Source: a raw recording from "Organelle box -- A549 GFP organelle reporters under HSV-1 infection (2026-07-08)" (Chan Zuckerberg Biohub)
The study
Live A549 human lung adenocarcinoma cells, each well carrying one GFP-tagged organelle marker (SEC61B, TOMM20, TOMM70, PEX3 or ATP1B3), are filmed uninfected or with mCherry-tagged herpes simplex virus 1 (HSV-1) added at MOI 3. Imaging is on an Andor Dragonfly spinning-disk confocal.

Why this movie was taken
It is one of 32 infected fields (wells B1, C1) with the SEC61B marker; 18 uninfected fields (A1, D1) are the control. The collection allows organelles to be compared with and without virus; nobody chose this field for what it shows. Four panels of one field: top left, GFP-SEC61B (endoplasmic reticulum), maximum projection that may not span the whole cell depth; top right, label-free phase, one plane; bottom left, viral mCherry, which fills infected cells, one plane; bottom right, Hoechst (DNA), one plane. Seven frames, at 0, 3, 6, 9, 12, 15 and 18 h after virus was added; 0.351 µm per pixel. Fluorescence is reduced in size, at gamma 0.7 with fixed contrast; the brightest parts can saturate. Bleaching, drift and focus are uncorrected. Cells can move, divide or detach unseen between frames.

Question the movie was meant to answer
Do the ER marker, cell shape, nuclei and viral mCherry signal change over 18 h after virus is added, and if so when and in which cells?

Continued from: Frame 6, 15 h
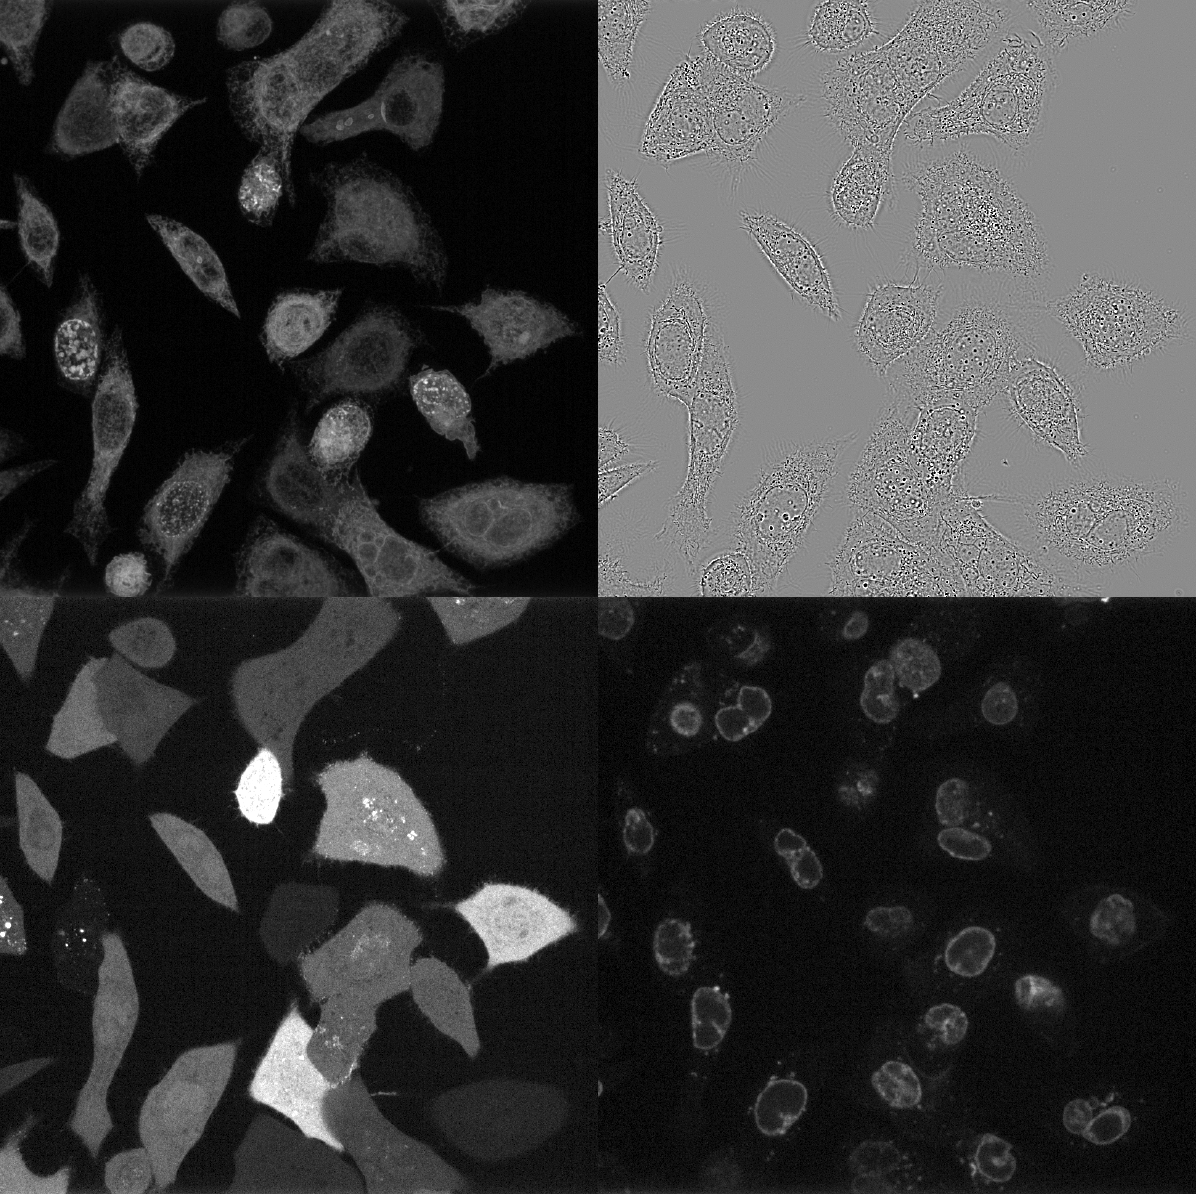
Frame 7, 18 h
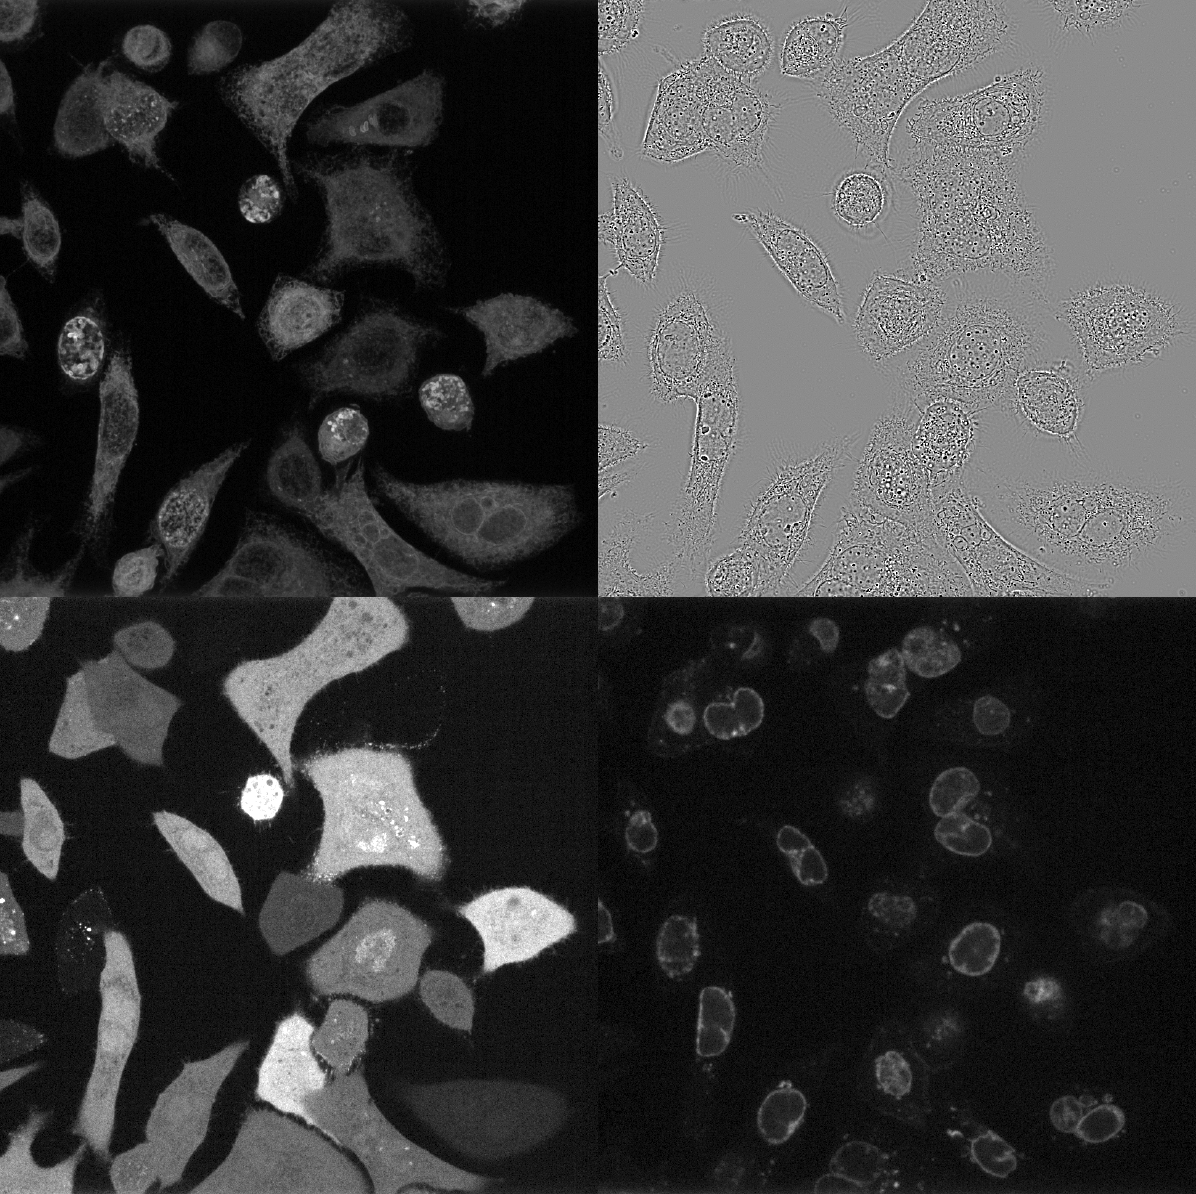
Viral expression is still climbing cell by cell: the large lower-edge cell and the tailed cell brighten three- to fourfold, while the double-nucleus cell at lower right stays dim, the small upper-edge cell carries only a trace, and the elongated upper-right cell remains negative. mCherry puncta line the latter's edge, possibly virus or debris from neighbours.

The tailed cell and its former neighbour brighten together around both nuclei, and their SEC61B has also evened out, which favours fusion. The joined body also shows more mCherry-free vacuoles. By contrast, the central spread cell and the neighbour below, which had matched in mCherry, now stand apart across a clear gap.

In the central spread cell, mCherry concentrates further inside the nucleus, to about 1.4 times its surroundings, where Hoechst leaves a dim interior; a patch over one nucleus of the bright two-nucleus cell looks similar. This fits a viral product gathering in replication compartments.

SEC61B condenses into coarser clumps within the nuclear outline in several cells, including the nearly mCherry-negative punctate one, while many positive cells keep a spread network. ER remodelling therefore follows its own course, perhaps set by infection stage. The two cells that earlier held dense SEC61B masses have pulled in to balls carrying such clumps. The brightest round cell shrinks to a vacuolated ball, possibly dying, but most infected cells remain attached.

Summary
HSV-1 takes over A549 cells by expressing and replicating its genome in the nucleus and making its glycoproteins at the ER. At 0 h the cells are flat, with lacy ER, textured nuclei and no mCherry. Three retract by 3 h, two already with a trace of mCherry, and most by 6 h, while only two cells clearly express mCherry; both have re-spread. Expression then advances cell by cell: several weak positives at 9 h, more by 12 h and nearly every cell by 15 h, probably because infections began or progressed at different rates, with second-round infection possible for the latest. From 9 h, and more clearly at 15–18 h, many nuclei lose textured chromatin and keep a Hoechst rim around a dim interior, as expected if replication compartments displace host chromatin (PMC6832731). SEC61B puncta appear over one nucleus at 12 h, and by 15–18 h several cells carry coarse clumps there, while many strongly positive cells keep a spread network. At 18 h the brightest round cell is a vacuolated ball, possibly dying, but most cells remain attached.

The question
Largely answered. All four readouts change. Shape changes first (3–6 h), often before clear mCherry, and is partly reversible. ER-covered area falls from 66% of the field to 45% at 6 h and 40% at 18 h, and also falls in one other field of this well and one of well B1; in two uninfected fields it rises to about 90% or more as cells spread and divide. mCherry is clear in two cells at 6 h, several at 9 h and most at 15 h; at 18 h one elongated cell remains negative, and a small upper-edge cell and the punctate cell nearly so. Nuclear rims begin at 9 h and are common by 15–18 h here and in the other infected fields, but are rare in the uninfected ones. Nuclear SEC61B clumps affect a subset from 12 h and do not follow mCherry level; dense masses beside the nucleus also occur at 0 h and in uninfected cells, so they are not evidence of infection. The uninfected fields make imaging stress an unlikely cause of retraction, though they cannot separate virus contact, viral genes and other components of the inoculum. Bleaching and focus still limit brightness comparisons.

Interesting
1. SEC61B clumps fill the nuclear outline even in a nearly mCherry-negative cell and do not coincide with its mCherry puncta, which argues against bleed-through. They could be remodelled nuclear envelope or perinuclear ER, perhaps in infections that express the reporter poorly. I am confident of the clumps, not their depth or cause. Optical sections with lamin and viral-protein staining, then electron microscopy, would test this.

2. From 15 h, and more strongly at 18 h, mCherry concentrates in the Hoechst-dim nuclear interior of the central spread cell (about 1.3 then 1.4 times its surroundings), and a similar patch lies over one nucleus of the bright two-nucleus cell. A viral fusion protein or trapped reporter may gather in replication compartments. Confidence is moderate. Co-staining for ICP8, labelling viral DNA and blocking its synthesis would test it.

3. The tailed cell and its upper neighbour, separate and at or barely above background in mCherry at 12 h, share similar mCherry and SEC61B around two nuclei at 15–18 h. Virus-driven fusion is plausible; confidence is moderate, since another touching pair with matched mCherry at 15 h proved separate at 18 h, although that pair never matched in SEC61B. Cell fusion is typical of certain HSV-1 mutants (PMC5962101), and the strain here is not stated. Faster imaging with a membrane dye, mixing two differently labelled populations, or blocking glycoprotein B would decide.

